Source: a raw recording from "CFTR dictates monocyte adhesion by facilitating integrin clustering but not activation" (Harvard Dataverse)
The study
The authors ask how CFTR, the channel mutated in cystic fibrosis, affects monocyte adhesion and the integrins that mediate it. In this assay monocytes are perfused through a chamber that the paper describes as coated with P-selectin and ICAM-1.

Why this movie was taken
It is one field of many, recorded on three days with or without the chemokine CCL2 and with 0, 10 or 50 µM CFTR inhibitor, to compare cell behaviour under flow. Here there is 50 µM inhibitor (compound and timing not recorded) and no CCL2 (inferred from the folder label). 'Adherence' is the assay's name, not a description of each cell. The cell source is not recorded for this assay; other folders use human blood monocytes. The image is transmitted light with DIC-like relief; nothing is fluorescent, so integrins cannot be seen. Dark bands at top and bottom appear to be channel walls. Flow is right to left (inferred). There are 30 raw frames, 0.1 s apart (inferred), from 0 to 2.9 s, at about 0.97 µm per pixel (inferred), without registration or shading correction. Shear stress and time since perfusion began are unknown. Cell density varies between fields, and one short field cannot show a treatment effect.

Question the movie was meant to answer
How do monocytes treated with CFTR inhibitor, without CCL2, behave on this coated surface under flow?

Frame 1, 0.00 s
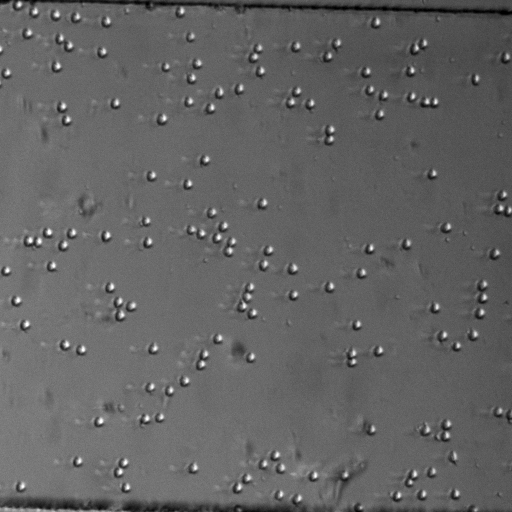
Monocytes are being carried across a surface that imitates inflamed vessel wall. In other work, PSGL-1 on the monocyte binds P-selectin through fast, short-lived bonds that let the cell tether and roll. Firm arrest needs β2 integrins such as LFA-1 to shift to a high-affinity state and grip ICAM-1, a shift that CCL2 normally triggers through CCR2. CCL2 is absent here, so any arrest would have to come from integrins that are already active or are activated some other way, perhaps by selectin engagement. The CFTR inhibitor asks whether blocking this anion channel changes that balance.

At this moment well over a hundred monocytes lie in focus between the channel walls, so most are probably at or very near the coated surface. Nearly all are compact and round, with no clear spreading or polarisation, which fits cells that are rolling or only recently arrested. Many sit in pairs or short chains, possibly because a captured cell helps catch the next, though chance or clumping could do the same. The faint marks beside many cells lie on the inferred downstream side, so they are probably optical ghosts rather than membrane tethers, which would trail upstream. One frame cannot separate rolling from arrest; displacement over the coming seconds will.

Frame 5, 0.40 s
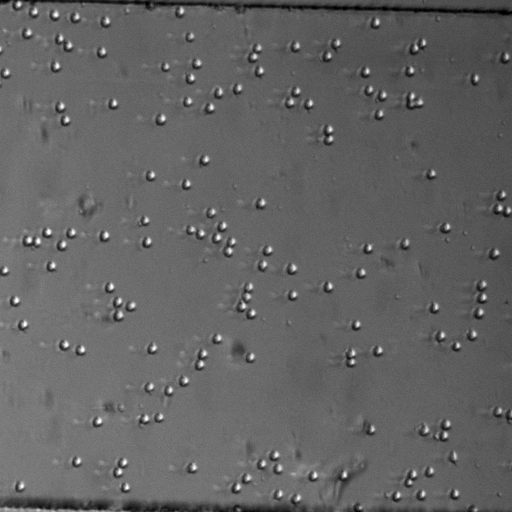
Most of these monocytes are rolling, not arrested. Against debris that stays fixed on the surface, most cells advance only about 0.5 to 1 µm in 0.4 s, roughly 1 to 3 µm/s, all in the flow direction. In the same interval at least two faint streaks, probably unbound cells carried out of focus above the surface, cross most of the field within 0.1 s, about 4 mm/s. The monocytes at the surface are therefore strongly held back: short-lived bonds, probably P-selectin with PSGL-1, must be forming ahead as others break behind. A few cells barely move, but this interval is too short to tell slow rolling or pausing from integrin-held arrest.

One touching pair shows what happens when the bonds fail. After edging forward about 1 to 2 µm, both cells leap some 13 µm together within 0.2 s, blurred in mid-jump, then almost stop beside a neighbouring monocyte. Rolling neutrophils make such forward jumps, usually smaller, when a load-bearing membrane tether breaks (PMC4928115), so this pair probably lost bonds faster than it formed them. The two stayed together, so they probably cling to each other. The neighbour may have blocked or caught them, or fresh selectin bonds may have formed there by chance. An unbound cell passes within about 15 µm to one side as they jump; whether it disturbed them is unknown.

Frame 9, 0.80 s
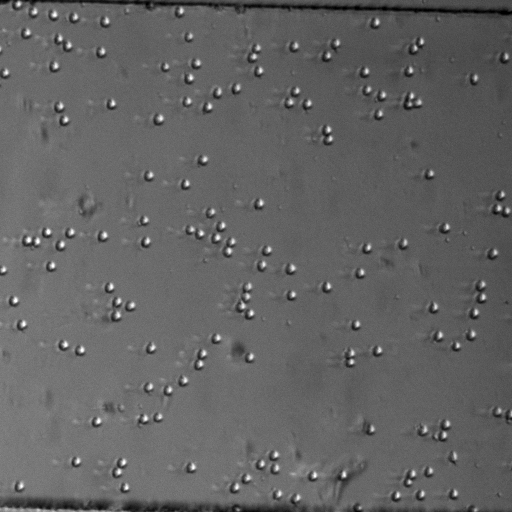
Most monocytes keep rolling slowly, advancing about 0.5 to 1 µm downstream in 0.4 s, so the balance between bonds breaking behind and forming ahead is holding. Each cell seems to keep its own balance. In one touching pair one cell advances about 1.4 µm while its partner moves about 0.3 µm. Another monocyte, in a loose row of three, moves about 4.6 µm, mostly in one burst lasting 0.2 s, while the other two creep less than 1 µm. Neighbours should feel similar flow, so the differences probably reflect chance bond rupture and how many bonds each cell holds.

The pair that leapt earlier has stayed captured, moving only about 1 µm beside its neighbour, so new bonds or contact with that cell has probably restrained it.

Several scattered monocytes advance only 0.1 to 0.3 µm. Integrin binding to ICAM-1 could hold them back, but so could a long selectin-bond pause; they remain round, with no visible spreading to support firm adhesion.

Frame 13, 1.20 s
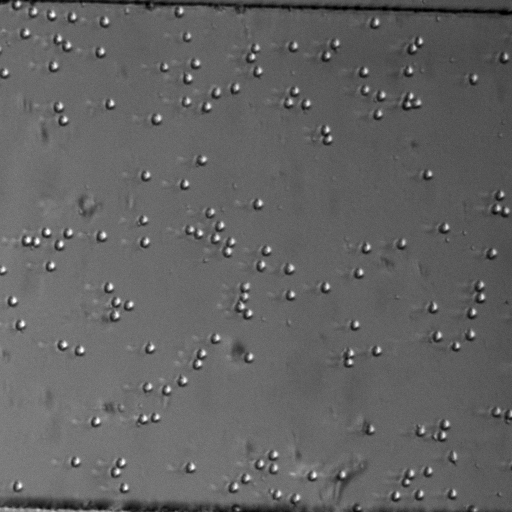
The monocytes remain in slow, selectin-like rolling. Most advance about 0.5 to 1.2 µm downstream in 0.4 s, the fastest about 3 µm, and none visibly breaks free as the earlier pair did. The fastest, an isolated monocyte, covers its 3 µm in small, fairly even steps, as expected if many weak bonds turn over and share the load. With so few bonds that each rupture mattered, it would probably lurch and pause. A probable unbound cell meanwhile crosses the field in under 0.2 s, showing how strongly the bonds hold the rollers back.

Contact does not lock cells into one speed. In a stack of four, the farthest upper monocyte advances about 2 µm while one lower in the stack moves only about 0.7 µm, so each probably depends mainly on its own bonds to the surface.

In a loose chain of about seven monocytes, three move only 0.2 to 0.3 µm while the others keep close to the ordinary pace. The slow ones may hold more or stronger bonds, possibly including integrin to ICAM-1, or simply be between ruptures. They stay round, so firm adhesion remains unproven.

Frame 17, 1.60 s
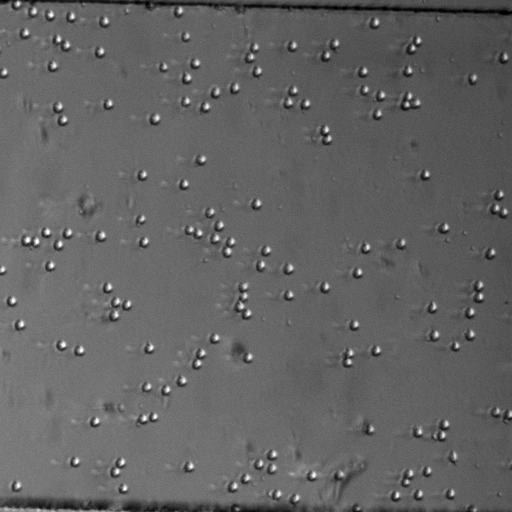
The monocyte population is still rolling slowly: most cells advance about 0.5 to 1.1 µm downstream in 0.4 s and none visibly detaches, so bond formation continues to keep pace with bond loss. The fastest, an isolated cell, covers about 3.4 µm (roughly 8 µm/s) in small steps of 0.5 to 1.3 µm. For now it probably holds fewer bonds, or shorter-lived ones, than its slower neighbours, but still enough to prevent a leap.

In a loose trio, the downstream monocyte moves about 2.8 µm while the others creep only about 0.5 µm, so it draws away from them. Loose neighbours evidently do not impose a shared speed.

The chain of about seven monocytes moves 0.2 to 0.8 µm, overlapping the ordinary pace. One member has covered only 0.2 to 0.3 µm in each 0.4 s so far, which makes a single chance pause less likely, but slow selectin rolling could still explain it without integrin arrest. One pointed, stationary cell-like object near the channel wall could be firmly attached or damaged; its shape alone does not prove spreading.

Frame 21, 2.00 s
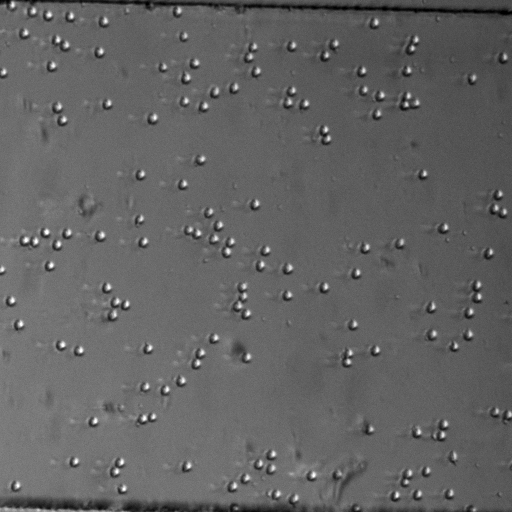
Monocytes are still rolling slowly under steady bond turnover: most advance about 0.5 to 1.1 µm downstream in 0.4 s and several about 2 µm. The exception lies beside a channel side wall. This monocyte had crept only about 0.3 µm per 0.4 s until now, then covers about 5 µm, peaking near 18 µm/s, without being swept away. It has probably lost a long-lived bond, or slipped off a snag at the wall, while other bonds still restrain it. Two probable unbound cells passing meanwhile travel at about 2 mm/s or more.

In one close pair, the upstream monocyte advances about 2.5 µm and closes on its partner, which moves only about 0.4 µm. The slower cell does not visibly stop it; the two may be sliding or pivoting against each other, each keeping its own bonds to the surface.

The chain of about seven cells creeps about 0.3 to 1.2 µm. Small displacements repeated in the flow direction favour very slow rolling over firm integrin arrest. The pointed object shows no measurable movement while even the slowest round cells near it creep, so it remains the best candidate for firm attachment, though two seconds cannot establish it.

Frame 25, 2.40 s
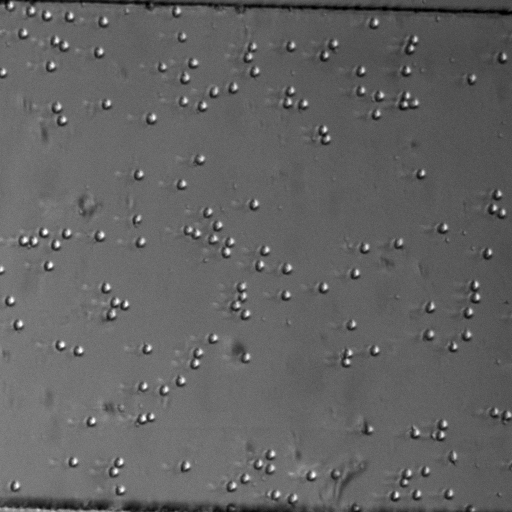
The monocytes are still in slow rolling, with no visible detachment and no clear passage from rolling to arrest. Most advance about 0.5 to 1.1 µm downstream in 0.4 s, so the population has kept much the same pace since the start, as expected if bond turnover is near a steady state. Without CCL2 little may be driving integrins to their high-affinity form. In neutrophils on P-selectin, integrin activation begins locally within a second but takes minutes to spread over the cell (PMC9692129), so 2.4 s is too short to exclude slower activation, or to credit the inhibitor.

Two neighbouring isolated cells each advance about 2.5 µm, one in even steps and the other mostly in a late burst, so the first probably shares its load among more bonds. The fastest monocyte, the downstream member of a loose trio, covers about 2.7 µm while its nearest upstream neighbour moves about 0.9 µm, widening their gap. The cell released beside the wall has slowed to about 1.5 µm, so its bonds have probably re-formed.

The chain of seven advances 0.3 to 0.9 µm. Most of it now keeps near the ordinary pace, so there is no clear sign of a special sticky patch. The pointed object stays fixed.

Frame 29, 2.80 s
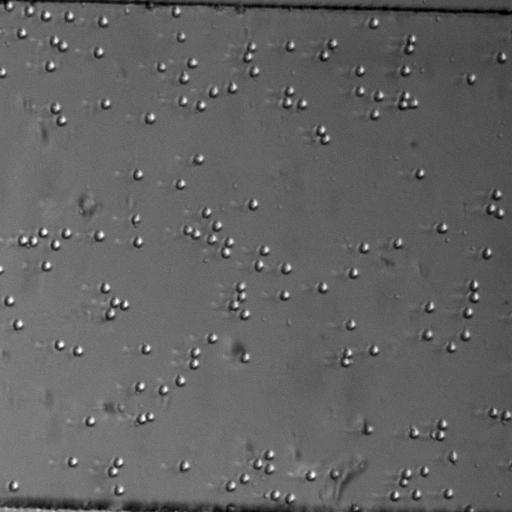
The monocytes finish this stretch still rolling slowly, with bond turnover close to balanced: most advance about 0.5 to 1 µm downstream in 0.4 s, the fastest about 3 µm (roughly 7 µm/s). None visibly tears free or goes from rolling to a lasting stop.

Touching cells still travel at their own speeds. In one pair the upstream monocyte moves about 2.7 µm and its partner about 0.7 µm, bringing them almost level; in another, the leading cell moves about 2 µm while its partner moves about 0.6 µm. These cells may pivot or slide against each other, but contact does not seem to pool their surface bonds.

The chain of seven creeps 0.2 to 1.3 µm and the pointed object stays fixed. Overall, this inhibitor-treated field without CCL2 shows mostly slow, round, selectin-like rollers, with one obvious escape, by the pair early on. Low-level integrin binding could still be slowing some cells, and only comparison with other fields can show whether CFTR inhibition matters.

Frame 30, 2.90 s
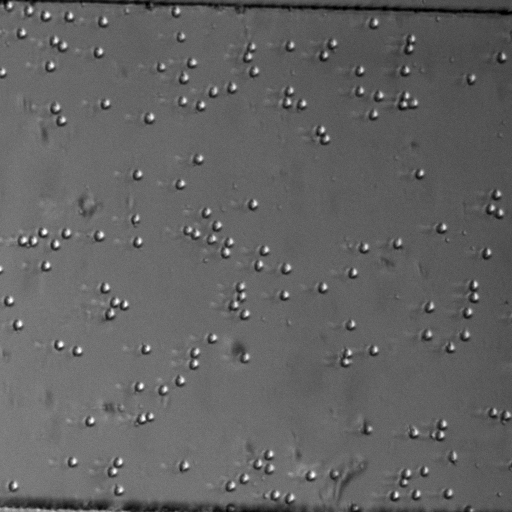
The monocytes do not visibly change their behaviour in this last 0.1 s. Most shift by only about 0.1 to 0.3 µm, close to the limit of what can be measured, and two by about 1 µm downstream, as expected if the same slow rolling simply continues. No cell visibly tears free, and the touching pairs and small clusters keep their arrangement, so surface bonds are still holding the cells against the flow.

A cell that seems still over so short a step cannot be called arrested: a roller moving at a few micrometres per second would look the same, as would one paused on a selectin bond. The cells also stay round, giving no sign of the spreading that would support firm integrin adhesion. The movie therefore ends with slow, probably P-selectin-supported rolling, any integrin contribution unresolved, and the inhibitor's effect untested within this single field.

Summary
Monocytes under flow roll because bonds to the coated surface, probably PSGL-1 on P-selectin, break behind each cell as others form ahead. Firm arrest would need high-affinity integrins holding ICAM-1. From 0 to 2.9 s nearly all the round cells advance downstream while surface marks stay fixed. Typical cells travel about 6 µm in total (about 2 µm/s), the fastest about 12 to 15 µm. About eight faint streaks, probably unbound cells out of focus above the surface, sweep past at 2 to 4 mm/s, about a thousand times faster. Between 0.1 and 0.3 s one pair leaps about 13 µm, evidently losing its hold, then almost stops beside a neighbour and stays captured to 2.9 s. At 1.6 to 2.0 s a slow cell beside the side wall lurches about 5 µm and slows again. No other clear escape occurs, and no roller passes into lasting arrest. Even the slowest round cells advance about 2 µm over the movie, so those that looked still over 0.4 s were rolling slowly. Only a pointed object near a channel wall, possibly a damaged or attached cell, stays fixed. The rollers remain round, without visible spreading.

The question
The movie answers partly. In this field, with inhibitor and without CCL2, the monocytes mostly roll slowly and stay captured; comparing 0.00 with 2.90 s shows this best, and 0.00 to 0.40 s contains the one escape and recapture. Whole-movie displacement argues against firm arrest for most cells, though brief or weak integrin bonds could still slow them. A second field with 50 µM inhibitor and no CCL2 looks alike (about 7 µm), and two fields with neither also mostly roll (about 6 and 9 µm), so rolling does not depend on the inhibitor. With CCL2, about four in five tracked objects, mostly cells, move less than 1 µm, both without inhibitor and with 10 µM, one field each. Such arrest is thus detectable and is absent here. Slow rolling fits P-selectin and PSGL-1 but does not identify the molecules. Whether CFTR inhibition changed speed or arrest needs many matched 0, 10 and 50 µM fields, with and without CCL2. Speeds rest on inferred scale and timing, and shear is unknown.

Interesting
1. Fast and slow monocytes do not stay that way. Over 2.9 s one covers about 2 µm and another about 13 µm, but the faster one speeds up and slows down. Across the field a cell's pace predicts its pace in the next 0.4 s, yet its pace in the first 0.4 s says almost nothing about 2.4 s later. Bond number or local coating probably changes as each cell rolls; a few steadily slow cells could hold more PSGL-1 or active integrin. I am confident of the fluctuation, not the cause. Track longer, stain the same cells for PSGL-1 and active β2 integrin, and map the coating.

2. Upstream partners in two close pairs advance about 12 and 9 µm while their partners move 5 and 4 µm; the first also shifts sideways. Cells may pivot around each other while holding separate surface bonds. I am fairly sure of the motion. High-speed imaging with PSGL-1 or L-selectin blockade could test whether they adhere to each other.

3. The escaping pair stops beside another monocyte, which may have helped recapture it. It jumps as an unbound cell passes within about 15 µm to one side, which may or may not have disturbed it. This is one event and could be chance. Count escapes against passing cells, and recaptures near and far from cells, with L-selectin or PSGL-1 blocked.

